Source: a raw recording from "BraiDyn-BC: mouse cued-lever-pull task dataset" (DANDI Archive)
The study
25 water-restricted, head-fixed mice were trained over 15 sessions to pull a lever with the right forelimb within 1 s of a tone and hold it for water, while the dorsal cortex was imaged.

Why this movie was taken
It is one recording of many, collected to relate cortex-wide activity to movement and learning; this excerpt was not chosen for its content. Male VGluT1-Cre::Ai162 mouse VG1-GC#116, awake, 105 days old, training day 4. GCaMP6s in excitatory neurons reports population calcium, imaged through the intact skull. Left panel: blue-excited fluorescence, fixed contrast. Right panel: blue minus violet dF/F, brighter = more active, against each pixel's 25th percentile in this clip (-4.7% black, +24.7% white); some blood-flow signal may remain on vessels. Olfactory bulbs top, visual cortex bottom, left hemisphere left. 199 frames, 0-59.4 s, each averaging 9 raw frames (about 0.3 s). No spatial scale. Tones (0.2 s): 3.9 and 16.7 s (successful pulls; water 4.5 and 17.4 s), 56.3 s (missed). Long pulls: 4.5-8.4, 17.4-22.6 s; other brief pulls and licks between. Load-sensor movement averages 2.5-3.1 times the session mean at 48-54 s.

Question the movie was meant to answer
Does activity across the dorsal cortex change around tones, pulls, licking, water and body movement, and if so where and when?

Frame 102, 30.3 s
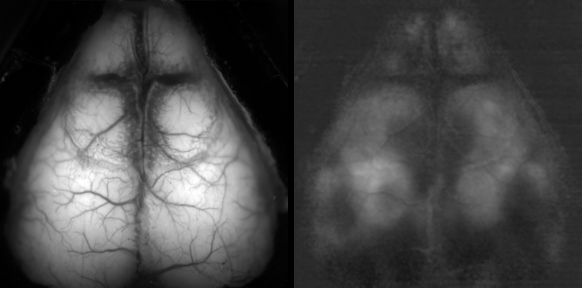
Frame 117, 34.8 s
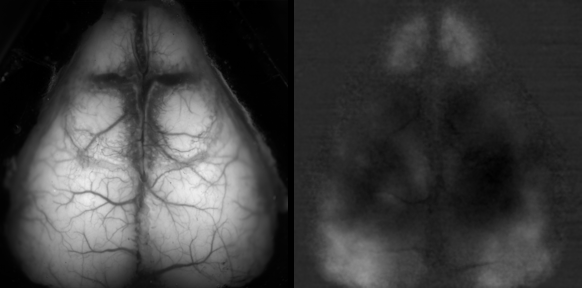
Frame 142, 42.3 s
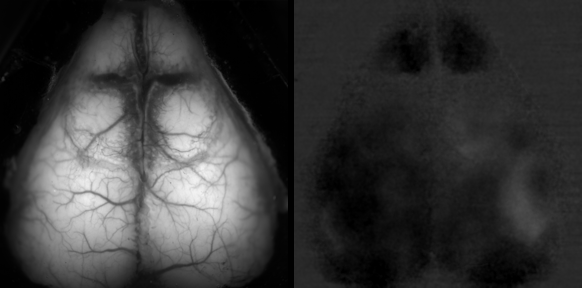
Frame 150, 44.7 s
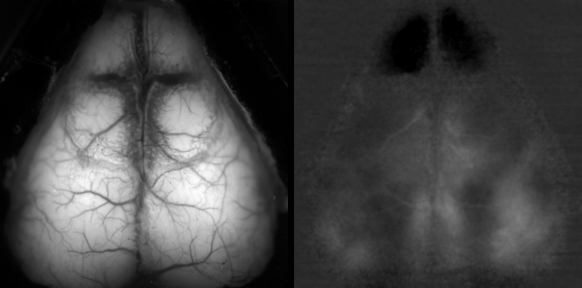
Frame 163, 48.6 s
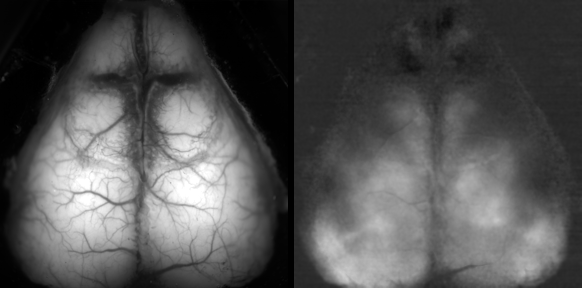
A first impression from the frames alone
Two different pairs of midline strips, one with visual bursts and a more posterior one without. Frames: in the close-ups, the strips accompanying the visual burst at 39.0 s (and a fainter version at 34.8-35.4 s) lie clearly further forward than those at 44.1-44.7 s, with little overlap along the midline. The anterior pair appears with strong visual activity and deep somatosensory troughs. The posterior pair appears while visual cortex is not bursting and before the veins flare, with medial frontal and right posterolateral cortex following. The notes treated both as one medial parietal or retrosplenial signal. Known: medial frontal, cingulate and retrosplenial cortex differ in their visual connections. Inference: there may be two separable midline modules, perhaps a cingulate/anterior medial one tied to visual or eye-movement events and a retrosplenial one tied to orienting or movement preparation.

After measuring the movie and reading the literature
A midline spot flickers with visual cortex
In this mouse a pair of patches beside the midline brightened with two bursts in visual cortex, while a pair further back brightened once without such a burst; the front pair fits a known visually responsive frontal area, but the two places mostly rise and fall together, so two separate modules are not shown.

The tests that the two-module claim most needs came out against it or could not be run. Joint factorisation of three same-mouse clips gives one midline component, and anterior and posterior strips correlate at 0.94-0.96 in 3 of 3. Eye movement, atlas registration, the violet channel and whole sessions were unavailable.

What is seen is real. Visual cortex burst at 35.1 and 39.0 s, and both times a pair of short patches lit beside the midline, well forward of visual cortex, while flanking somatosensory cortex was dark. At 44.1-44.7 s a different pair lit about 40 pixels further back, with visual cortex near or below baseline until the last frame. That is two anterior events and one posterior event. The patches lie beside the sagittal sinus, and the posterior pair precedes its brightening.

The link between the anterior pair and visual cortex is moderate. Anterior exceeds posterior at 15 of 21 visual peaks in three clips of this mouse (13 of 19 without the two index bursts). Controlling for the posterior strip, without global regression, the link is positive in 6 of 6 hemispheres of this mouse and significant in 4; it is also present in both hemispheres of mouse #130 and in none of four in #127 and resting #124. Under a stricter best-position null, only 4 of 12 hemispheres pass. A shared medial signal with a visual-linked increment at its front, in some mice, describes this better than two modules.

Posterior-minus-anterior activity does not rise before 41 isolated pull onsets in three clips, so movement preparation is unsupported; eye movement and orienting remain untested.

Could processing have made it? Averaging nine frames merges events within 0.3 s, so order inside a burst is unknown. The violet subtraction may leave blood signal, and a vein lies near the trough between the pairs. The 25th-percentile baseline sets zero per pixel, and contrast with low somatosensory cortex exaggerates the strips; neither easily moves a peak 40 pixels between frames. Global regression could sharpen the island in seed maps, but the left-hemisphere link persists without it and without the two bursts; the right does not reach significance in this clip. A one-minute excerpt gives few events.

The nearest paper opened, Peters and colleagues, reports that midline cortex near bregma responds to visual stimuli even in untrained mice; Murakami and colleagues found retrosplenial and M2/cingulate cortex as two visually responsive areas. What is left as new is small: the same places co-active without a presented visual stimulus, and differing from moment to moment. The dataset paper's passages that I read do not mention it. Area names are inferred from proportions.

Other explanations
Two independent midline modules: distinct shapes and anterior-only V1 linkage favour it; r 0.94-0.96 and the single factor go against it; about 10%.
Haemodynamic or venous artefact: the strips lie 10-18 px off the sinus and precede its flare; but a bridging vein at y~200 (left) lies near the trough, the olfactory bulbs darken to the display floor around the posterior event, and the violet channel is not available. Regressing sinus, vein, S1 and global signals leaves a V1 partial r of 0.52-0.54 L and 0.33-0.40 R at y 175-185 in main (0.18-0.22 L, about 0 R in 16130709; 0.22-0.28 L, about 0 R in 16130706), blurred backwards to y~195; about 10%.
Contrast effect of low flanking S1: explains much of the visibility, not the along-strip position difference; about 10% as a whole account.
Posterior pair as movement preparation: one pull follows at 44.7 s, but posterior-minus-anterior does not rise 0.6-0.3 s before 12, 15 and 14 pull onsets (p 0.55, 0.91, 0.99, the last in the opposite direction); unlikely.
Eye movement or orienting: cannot tell; no eye data here.

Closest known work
NEAREST: PMC9631115 (Peters et al. 2022, opened): widefield GCaMP6s; 'midline regions near bregma can respond to visual stimuli even without training', in posterior secondary motor or underlying anterior cingulate; retrosplenial active at movement onset. Same: place and visual link. Differs: stimulus-evoked. Left as new: only that it happens without an experimenter's visual stimulus in one-minute clips, and that the two midline places can differ from moment to moment.
PMC4458613 (Murakami et al. 2015, opened): gratings drive V1 and two separate non-visual areas, retrosplenial and M2/AC. Same: both places. Differs: evoked, lightly anaesthetised.
PMC7179949 (LocaNMF, opened): lists ACAd and RSP as separate atlas regions.
PMC5396297 (opened): Cg tied to visual/auditory networks, M2 to somatosensory ones.
PMC5328594 (opened): spontaneous mesoscale imaging including AC and RS; no matching passage found.
Not available: PMC3928052 and PMC6608481; Mohajerani 2013 known here only through its citation in PMC9631115.

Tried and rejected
Pre-pull rise of the posterior pair: none. Separate NMF/ICA components: none (a check failed on a software argument, a check on syntax). Template matching: scores for the two pairs correlate at 0.95-0.96 because both follow S1 (r -0.72 to -0.87), and neither tracks V1 well (anterior 0.18, 0.11, -0.27; posterior 0.06, 0.04, -0.36). A 0.15 margin gave anterior-like frames 118, 126, 127, 131 in main (118 and 131 built the template) and 1 and 3 in the other same-mouse movies, two of those four with raised V1; posterior-like frames 57, 148-150 in main and 5 each elsewhere, V1 -3.1 to 0.5. Frames with anterior above posterior by >1% do not all have high V1 (main 12 and 135: V1 -4.3, -2.9). V1 peaks where posterior exceeded anterior or tied: main 70, 127, 151; 16130709 65; 16130706 46, 115. The main movement bout (after 47 s) was excluded throughout; the positions used for the other mice were read by eye and in #130 the posterior position sits in the trough, so its partial r is not a clean retrosplenial control.

